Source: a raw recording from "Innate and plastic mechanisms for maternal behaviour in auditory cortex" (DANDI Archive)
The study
The authors image calcium in excitatory or inhibitory neurons of the auditory cortex of female mice during pure tones, recorded pup distress calls and calls morphed to be faster or slower. They ask how much cortical sensitivity to pup calls is innate and how experience with pups and oxytocin shape it.

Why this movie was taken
It is a baseline recording from a pup-naive virgin female (C57BL/6) before co-housing with a mother and litter. Inhibitory neurons carry a calcium indicator (not named) and brighten as calcium rises with firing. One grey in vivo two-photon panel. Pup calls morphed in tempo (changed inter-syllable interval) were played; the session name suggests call 61f, listed as prototypical. Sound times are not stored, so no change can be tied to a given call. The clip covers 58.11 s (228 frames, about 3.9 per s), from raw frames 180-413 of 1622. Each frame is a running mean of 7 raw frames (1.8 s), smoothed by 1.3 px and enlarged 1.5-fold, so brief events are blurred. Fine flickering grain is photon noise; contrast is fixed; motion and bleaching are uncorrected. Scale and imaging depth are not given; the picture may be rotated or mirrored.

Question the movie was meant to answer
Do inhibitory neurons in a pup-naive female change their calcium signal while tempo-morphed pup calls are played, and which cells do so?

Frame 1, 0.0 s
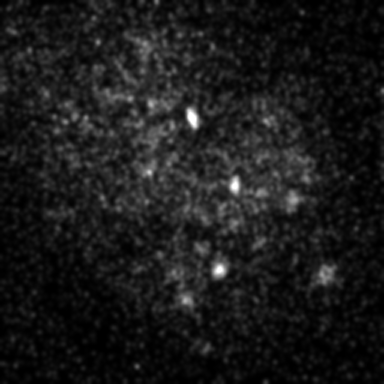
Inhibitory interneurons in the auditory cortex release GABA onto excitatory cells and each other, and so shape when and how strongly sound drives the circuit. In other work they make up roughly a fifth of cortical neurons. Fast-spiking parvalbumin cells get strong thalamic drive, while other classes respond later or mainly inhibit other interneurons; the marker here does not separate these types. When a labelled cell fires, calcium enters through voltage-gated channels and the indicator brightens, outlasting the spikes. The experiment asks whether this female, with no pup experience, already has interneurons that respond to pup calls and to changes in their tempo.

At the start, labelled cells are sparse, as expected for an inhibitory population. Three compact cell bodies stand out, two narrow and elongated and one round, while several others, including a broader one off to one side of the group, are only faintly visible. Between them lies a weak, patchy haze, probably neuropil: dendrites and axons of labelled cells plus out-of-focus signal. The bright cells may be firing, but high indicator expression, raised resting calcium or poor health would look the same in one frame. Faint cells may be quiet, weakly labelled or partly out of focus. Only change over time can separate these.

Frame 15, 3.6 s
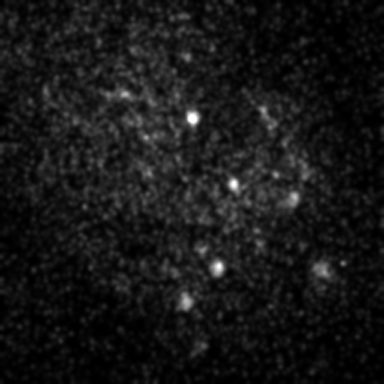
No labelled interneuron shows a clear calcium transient in these seconds. The three brightest cells stay bright throughout, as steady firing, high resting calcium or strong indicator expression would all allow; one short burst at the start would probably have begun to fade.

The two cells I called elongated become compact and round within about two seconds while staying in place. Cell bodies do not remodel that fast, so their earlier shape was probably brain movement smeared by the frame averaging, not morphology.

One faint cell near the round bright one becomes about half again as bright by 3.1 s and then begins to fade, the best candidate for rising calcium. Meanwhile the neuropil haze loses about a sixth of its signal, to a similar degree on both sides of the field, as labelled dendrites and axons would if an earlier input had ended and calcium was being cleared. The tissue seems to have moved slightly, so a small focus change could contribute to either trend.

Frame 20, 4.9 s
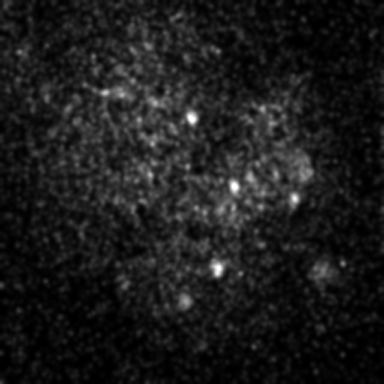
The labelled neuropil gains signal across the field, rising by about a quarter between roughly 3.8 and 4.9 s, as dendrites and axons would when a shared input, such as a call or a change in arousal, reaches many interneurons. The haze strengthens most around and beyond the middle bright cell. There a compact spot lights up between it and a smaller cell at the group's edge, and a pale, rounded patch emerges at the outer border, perhaps an out-of-focus cell or a knot of neurites.

A drift in focus could also reveal more haze, but the tissue hardly shifts sideways and the cell bodies do not mirror the neuropil. The broad isolated cell has been fading since the start, and the cell I named as the best candidate for rising calcium passed its peak near 3.1 s, before the haze rose. Calcium entry is therefore the better reading, although one rise cannot exclude movement and the averaging turns a sudden onset into a ramp.

The middle and round bright cells hold, while the furthest from the round one loses about a fifth. The small edge cell becomes more compact and its core slightly brighter.

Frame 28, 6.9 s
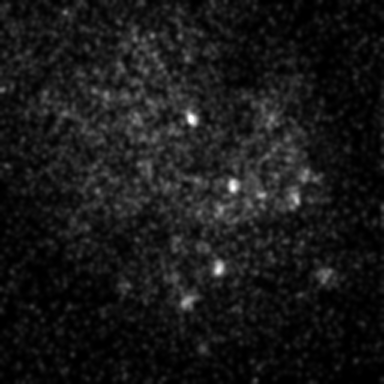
The neuropil signal falls back after its brief rise, peaking near 5.4 s and losing half of the gain by 6.4 s, with labelled dendrites and axons fading across the field. The compact spot between the middle and edge cells and the pale patch at the outer border fade with it. A rise over about a second and a slower fall over the next two is the course expected of a calcium transient from a shared input, stretched by the averaging.

The cell bodies take little part. The edge cell spreads and loses its compact core but keeps about the same total signal, the middle cell holds, and the round and furthest cells ease slightly. The faint cell near the round one recovers a little as the haze falls, by barely more than photon noise would allow, so it is weak evidence for the brain shifting through the focal plane. Inhibition between interneurons could also produce opposite changes, but nothing here shows it. Slight movement remains possible, yet it is not needed to explain the fading neuropil.

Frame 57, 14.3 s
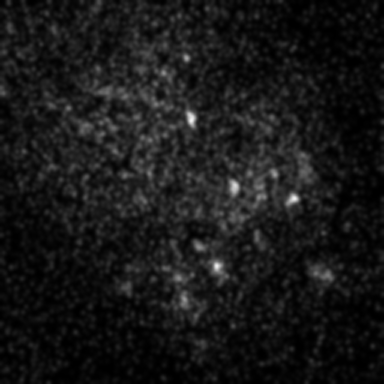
Two of the three bright interneurons dim and then recover, so their signal is not fixed. The middle cell loses about 40% of its signal between 6.9 and 8.2 s, stays weak until about 13 s and partly returns by 14.3 s. The round cell fades more slowly, is weakest near 10.8 to 11.8 s, then recovers. The third stays recognisable but is about a quarter dimmer by 14.3 s.

A pause in firing would let calcium be pumped out and renewed spiking would restore it, so these could be real calcium changes. But the middle cell also smears and loses its outline as it dims, and the faint neighbour of the round cell fades with the round cell, so movement out of focus remains at least as likely. The neuropil meanwhile stays low and level from about 8.7 to 13.8 s, so no shared input like the earlier one is visible.

The edge cell's core brightens from about 10.8 s and is compact and bright by 14.3 s, but its total signal hardly changes. The same light gathered into a smaller body suggests refocusing more than rising calcium.

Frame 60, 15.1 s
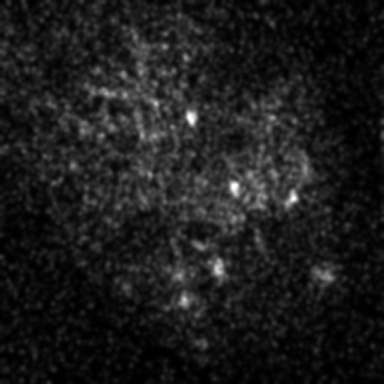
The labelled neuropil surges again, about ten seconds after its first rise, gaining roughly a third of its signal by 15.1 s as a shared input would produce in the dendrites and axons of many interneurons. It brightens on both sides of the field, most strongly around the middle and edge cells.

This time several cell bodies rise with it: the middle, round and furthest bright cells all gain, and so does the round cell's faint neighbour. Haze and somata brightening together fit shared excitation better than a focal shift that trades one for the other, although one rise of this kind in the cell bodies could still include tissue settling into focus.

Short, thread-like processes emerge from the haze, and the pale patch at the outer edge looks like a curved strand, probably neurite. Calcium entry makes thin processes stand out from the noise, so they need not have moved into the plane. The edge cell stays bright but elongates without a clear further rise. The repeat after about ten seconds raises the possibility of a regularly repeated event.

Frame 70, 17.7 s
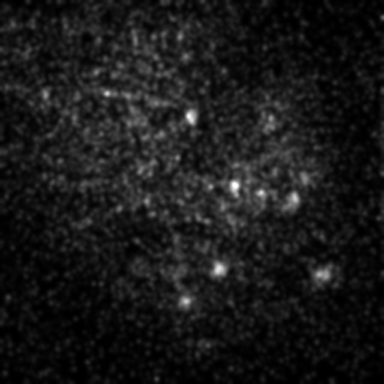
The labelled neuropil reaches the top of its second surge near 15.9 s, almost half again as bright as before it, then loses half of the gain by 17.4 s, as dendrites and axons would if a shared input ended and calcium was cleared. This repeats the quick rise and slower fall of the first surge.

The bright neurites become harder to follow as the signal falls, while one straight process stays visible and reaches toward the bright cell furthest from the round one, possibly as its dendrite. Photon noise can change which stretches of a weak neurite show, so these differences alone are poor evidence for a new focal plane.

Between the middle and edge cells a compact spot lights up by 16.4 s and is brightest near 16.9 s. The same place also brightened in the first surge, so it is probably a lasting structure, such as a thick process or a small soma, that takes in calcium with the neuropil. The round and middle cells peak near 16 s and the round cell's faint neighbour near 15.9 to 16.4 s, then all ease, as brief transients would. The edge cell dims.

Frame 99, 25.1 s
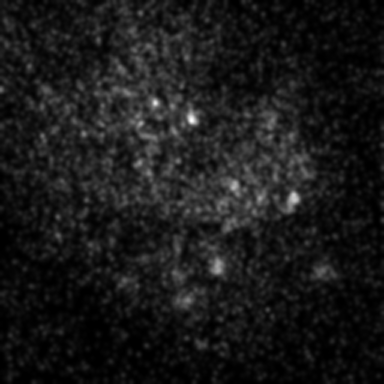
The labelled neuropil begins a third surge near 24.3 s, again about ten seconds after the last, and dendrites and axons are brightening by 25.1 s around the middle and edge cells and near the bright cell furthest from the round one. Three rises on one spacing point to an event repeated every 10.2 s. The played calls are the obvious candidate, but without sound times a repeated movement or arousal cannot be excluded.

Between surges, several cell bodies lose signal while the neuropil stays level. The broad isolated cell fades to about half from 19 s, the round cell softens after 21.5 s, and its faint neighbour becomes diffuse. Falling calcium after reduced firing could explain this slow decline, as could a slow drift in focus; it begins long before the neuropil rises, so it is not its mirror image. The middle cell dips near 22 s, recovers by 23.6 s and is weak again at 25.1 s.

The edge cell dims to 22.5 s and regains a bright, compact body by 25.1 s, partly before the surge. The compact spot beside the middle cell is lost by about 19.5 s, after the previous surge ended. The furthest bright cell persists without a clear transient.

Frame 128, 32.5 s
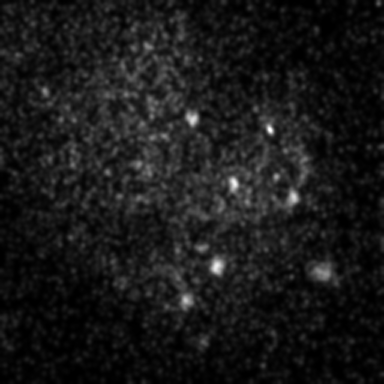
The labelled neuropil completes its third surge, peaking near 26.1 s about a third above its earlier level and returning almost to it by 29.7 s. The same quick rise and slower fall support calcium entering and being cleared from dendrites and axons after a repeated shared input.

The interneurons around the round cell gain signal only later, with the neuropil low. The faint neighbour stays diffuse until 28.7 s and is a bright, compact body by 31.2 s, and the broad isolated cell is brighter by 32.5 s. Calcium could be rising in these cells as they fire, but not in step with the surge. A thread-like process leading to the neighbour is clearest at 30.0 s, just before its body sharpens, so refocusing is also possible. The middle cell recovers by 28.2 to 28.7 s, softens near 30 s and partly returns.

A small spot appears inside the dark, rounded gap between the middle and edge cells, apart from the one that lit up in the second surge.

A small, intense spot appears beyond the middle cell, faint at 31.2 s and strong by 32.5 s, possibly calcium entering a small process or cell; whether it decays will be informative.

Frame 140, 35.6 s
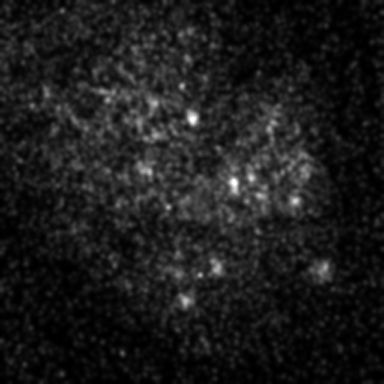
The labelled neuropil begins a fourth surge near 34.8 s, on the same ten-second spacing, and dendrites and axons are clearly brighter by 35.6 s, with compact spots lighting up again between the middle and edge cells. Repetition at the same sites favours a shared input taken in by the same processes over a fresh shift in focus.

The round interneuron brightens to about 33.3 to 33.8 s and then loses about 40% of its signal within a second, before the neuropil surge. A short burst of firing followed by calcium clearance could give this rise and fall. A pale body next to it fades over the same seconds and the edge cell also dims, so local tissue movement could do so too.

The intense spot beyond the middle cell falls to about half by 33.8 s and a third by 35.1 s, as a brief calcium transient would. But it elongates as it fades and a thin process occupies its place by 35.6 s, so it was probably a piece of neurite passing through focus, or local calcium within one.

The middle and furthest bright cells stay bright and compact, so any focus shift is uneven, or the round cell's decline is partly real.

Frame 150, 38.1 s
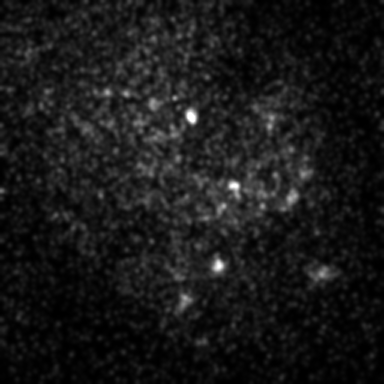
The labelled neuropil crests near 36.4 s and then fades across the field, completing its fourth surge as calcium is cleared from dendrites and axons. The compact spots between the middle and edge cells are brightest with it and then fade, and so does the patch at the outer edge, so these sites take part in the shared rise.

The round interneuron regains signal as the neuropil falls. Its body stays weak and blurred to about 36.9 s, then becomes bright and compact by 37.4 s and holds. Renewed firing could raise its calcium this quickly, and so could refocusing. The neuropil fades as it did after each earlier surge, so the opposite timing need not mean that one plane has replaced another. Its faint neighbour dims and lengthens meanwhile, so over these two seconds the two part ways.

The middle cell stretches, then shows a tapering tail from 36.9 s that shortens by 38.1 s, probably the base of a dendrite. The edge cell blurs and dims. The furthest bright cell becomes slightly stronger, too modestly to count as a clear transient.

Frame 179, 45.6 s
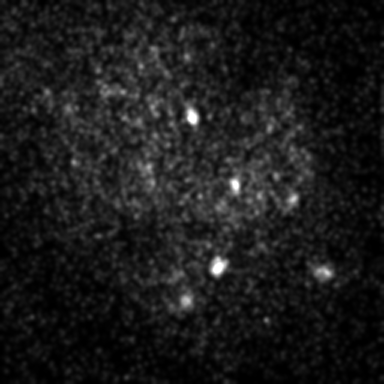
The interneurons dim together and then brighten together, the largest change in the cell bodies so far. The middle cell weakens by 39.4 s, and by about 41 s the furthest, middle and round cells and the faint neighbour are all low. Within about two seconds all four climb steeply: by 43.0 s the round and middle cells are at least twice, the neighbour three times and the furthest cell over half again as bright. The neuropil stays level meanwhile, so this is not another surge. A shared burst of firing, perhaps with arousal, could lift cells this far apart.

However, the tissue shifts slightly sideways near 41.5 s, and a pale rounded body appears beyond the round cell by 42.0 s and half fades by 44.5 s. A move of the somata into focus could therefore contribute. The round cell looks wider too, though clipping at its brightest core exaggerates that.

The neighbour peaks near 43.5 s and loses almost half by 45.6 s while the round and furthest cells hold, as a burst followed by calcium clearance would look; it is again a plausible transient. The broad isolated cell brightens only late. Near 44.8 s the neuropil starts to rise again, ten seconds after its last surge began.

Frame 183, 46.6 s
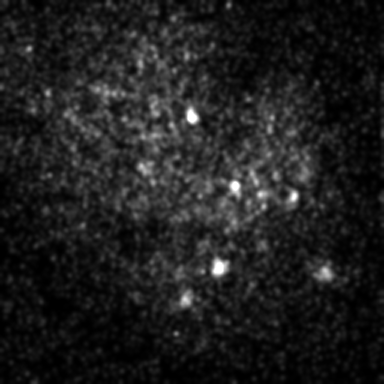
The labelled neuropil is in its fifth surge, half risen by 45.8 s and about a third above its earlier level by 46.6 s, again on the ten-second spacing. Dendrites and axons brighten across the field, and between the middle and edge cells the compact spots that lit up in earlier surges do so again. Return at the same sites on schedule is what a repeated shared input would produce, and is hard to obtain from irregular tissue movement.

The edge cell brightens modestly with them, becoming a compact crescent beside a dark, rounded gap. This gap could be its nucleus, which many calcium indicators largely avoid, or an unlabelled cell or small vessel outlined by neurites. The edge cell may share the input, but its gain is small and refocusing could add to it. A thin, beaded process below the two cells by 46.3 s may be a neurite made visible by calcium.

The middle cell changes from elongated to round with a short tail. The round and furthest bright cells hold without a clear transient, so the surge does not lift every cell body. The round cell's faint neighbour stops fading, so its supposed calcium clearance gains no further support.

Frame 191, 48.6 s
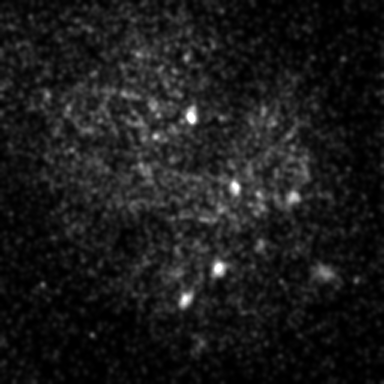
The labelled neuropil crests near 47.1 s, the brightest of its five surges, and is clearly falling by 48.6 s as calcium is cleared from dendrites and axons. The beaded process and the spots between the middle and edge cells persist to about 47.9 s and then fade with it.

The round cell's faint neighbour gains signal through the same seconds, becoming compact and slanted by 48.4 s, as renewed firing would produce, reviving it as a transient candidate. It goes on rising after the neuropil has turned down, so it is not simply following the surge. The round cell becomes narrower and dimmer and the broad isolated cell fades too, so neighbouring cells again part ways, which uneven tissue movement could also cause.

The edge cell's crescent blurs, leaving its dark gap unexplained, but its total signal holds. A short process below the middle cell and a loop around a dark centre at the outer edge look clearer by 48.4 s; with this much photon noise, that alone does not show a new focal plane. The middle and furthest bright cells lengthen without a clear transient.

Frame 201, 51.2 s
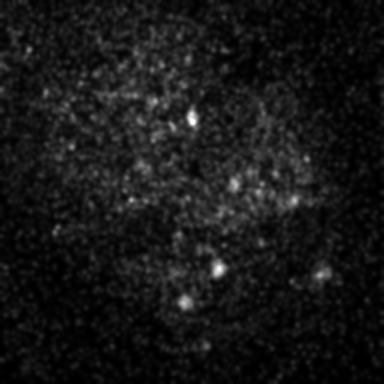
Several interneurons lose signal together near 50.2 to 51.2 s, as reduced firing and calcium clearance could produce. The middle cell leads, dimming from about 49.4 s and losing over a third by 51.2 s, when it is only a pale patch. The edge cell, the round cell's faint neighbour and the furthest bright cell then dim as well, the last by about a fifth. The neuropil meanwhile settles after its fifth surge.

Unlike its earlier smeared fades, the middle cell's decline begins without much blurring, but a soma slipping out of the focal plane would also shrink and fade. A fall shared by cells this far apart suits either a common drop in firing or a movement of the tissue.

A curved process, probably a dendrite, appears to arch from the round cell by 50.4 s and then weakens, and a short rod beside the furthest bright cell appears by 49.4 s and persists; both are near the limit set by photon noise.

The neighbour holds its rise to about 50.4 s, then dims and becomes round by 51.2 s. A rise and fall over several seconds suits a calcium transient, but the change of shape leaves refocusing possible. The round cell stays bright.

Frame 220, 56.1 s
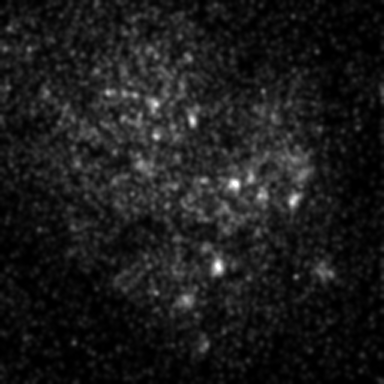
The labelled neuropil begins a sixth surge near 55.0 s, ten seconds after the fifth, and is about a quarter brighter by 56.1 s. Compact spots between the middle and edge cells light up with it as before, and a beaded, straight neurite and nearby spots stand out beside the furthest bright cell. The repeat strengthens the case for a regularly repeated input to labelled dendrites and axons.

The middle and edge interneurons gain signal too. The middle cell recovers gradually from about 52.7 s and is bright and compact by 56.1 s; the edge cell follows, slanted at 53.8 s and compact by 55.3 s. Both start before the surge, so the shared input can explain only part of their rise.

The furthest bright cell instead holds to 53.8 s, then loses half its signal and narrows by 55.8 s. Its loss also starts before the surge. Calcium clearance could dim the cell, but its change of shape favours a local focal shift.

The round cell's neighbour fades and blurs, leaving its slow rise and fall unresolved. The round cell dips near 55.3 s and recovers, without a clear transient.

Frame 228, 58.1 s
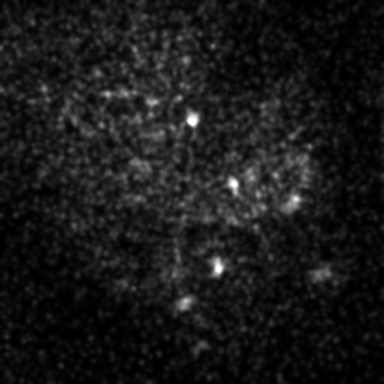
The labelled neuropil crests near 56.8 s and fades again, ending its sixth surge as calcium is cleared. The compact spot nearest the middle cell and the beaded neurite beside the furthest cell follow it down, so they need no change of focus to explain them.

The furthest bright interneuron regains the signal it had just lost, and the round cell's neighbour recovers with it, as renewed firing in both would produce. The furthest cell brightens steadily from about 56.3 s, changing from a narrow sliver to a full, round body by 57.9 s; the neighbour is compact by 57.1 to 57.3 s, then softens slightly. This reversal of shape keeps a focal shift likely for the furthest cell, although calcium could also have risen.

Across the clip, labelled dendrites and axons brighten six times, about 10.2 s apart, which irregular movement would not produce. A repeated stimulus, most likely the calls, is the best explanation, though movement or arousal locked to it could contribute. No cell body clearly follows every surge; the edge cell comes closest. Without sound times, the link to pup calls stays an inference and tempo sensitivity is untested.

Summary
Inhibitory interneurons restrain and time the auditory cortical response to sound; when a labelled cell fires, calcium enters and its indicator brightens. Here a sparse set of labelled cells sits in hazy neuropil, and the neuropil gives the clearest signal. Labelled dendrites and axons brighten six times, half risen at 4.4, 14.6, 24.8, 35.3, 45.8 and 55.6 s, by about a quarter to a half, and fade over the next two to three seconds. The spacing is about 10.2 s. The same neurites brighten each time and the tissue does not shift sideways with the rhythm, so this is most likely calcium rather than focus.

The cell bodies behave differently. Three stay recognisable for 58 s, with dips: the middle cell at about 8 to 13 s and 51 s, the round cell at 10.8 to 11.8 s and 35.6 s, and the furthest at 55 to 56 s. They and the round cell's faint neighbour tend to rise and fall together, most steeply between 41 and 43 s. Shared firing or movement through the focal plane could cause this; such movement of several microns is known from other awake recordings (PMC7318612). Averaging makes photon noise linger for about 2 s, so some thin "neurites", shape changes and modest swings in weak cells may not be biological.

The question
This movie answers the question only in part. The labelled processes of inhibitory neurons change on a regular rhythm, as a response to a regularly repeated sound would. A second baseline recording from this mouse, apparently of the same field, shows neuropil rises on the same spacing in five of six cycles. The played calls are the most likely cause, but no sound times are stored, and a movement or arousal evoked at the same moments could contribute. No cell body clearly follows every rise. The edge cell comes closest, along with compact spots between it and the middle cell, seen at 15.9, 36.4, 46.6 and 56.1 s. The neighbour's larger swings (31.2, 43.5 and 49.7 s) do not keep this rhythm. Nothing here shows a preference for any tempo, or for calls over other sounds. A review of earlier work says call-locked activity in left auditory cortex appears in mothers and experienced virgins but not naive ones (PMC13321355), so a sound response here would need testing against control sounds. One naive animal cannot show whether sensitivity is innate.

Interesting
1. The neuropil surges about every 10.2 s while most somata do not. Input to dendrites, or firing of labelled axons from elsewhere, could do this. The rhythm is clear, its cause inferred. The sound log, silent trials and video of the animal would test it, and sorting surges by tempo would address the original question.

2. Between 41 and 43 s four cells brighten together by half to threefold, with the neuropil level. This could be shared firing or somata moving into focus, since a small sideways shift occurs near 41.5 s. A calcium-insensitive second fluorophore would separate them.

3. A small, intense spot beyond the middle cell appears by 32.5 s and halves within about 1.5 s. It could be local dendritic calcium, or a process crossing focus. Faster, motion-corrected imaging with a structural marker would test this.

4. The edge cell borders a dark, rounded gap at 32.5 and 46.6 s that persists when the whole clip is averaged, so it is a stable structure. An unlabelled excitatory soma wrapped by inhibitory processes, a vessel or the cell's own nucleus could explain it. A depth stack with a vessel dye and an excitatory-cell label would distinguish them.

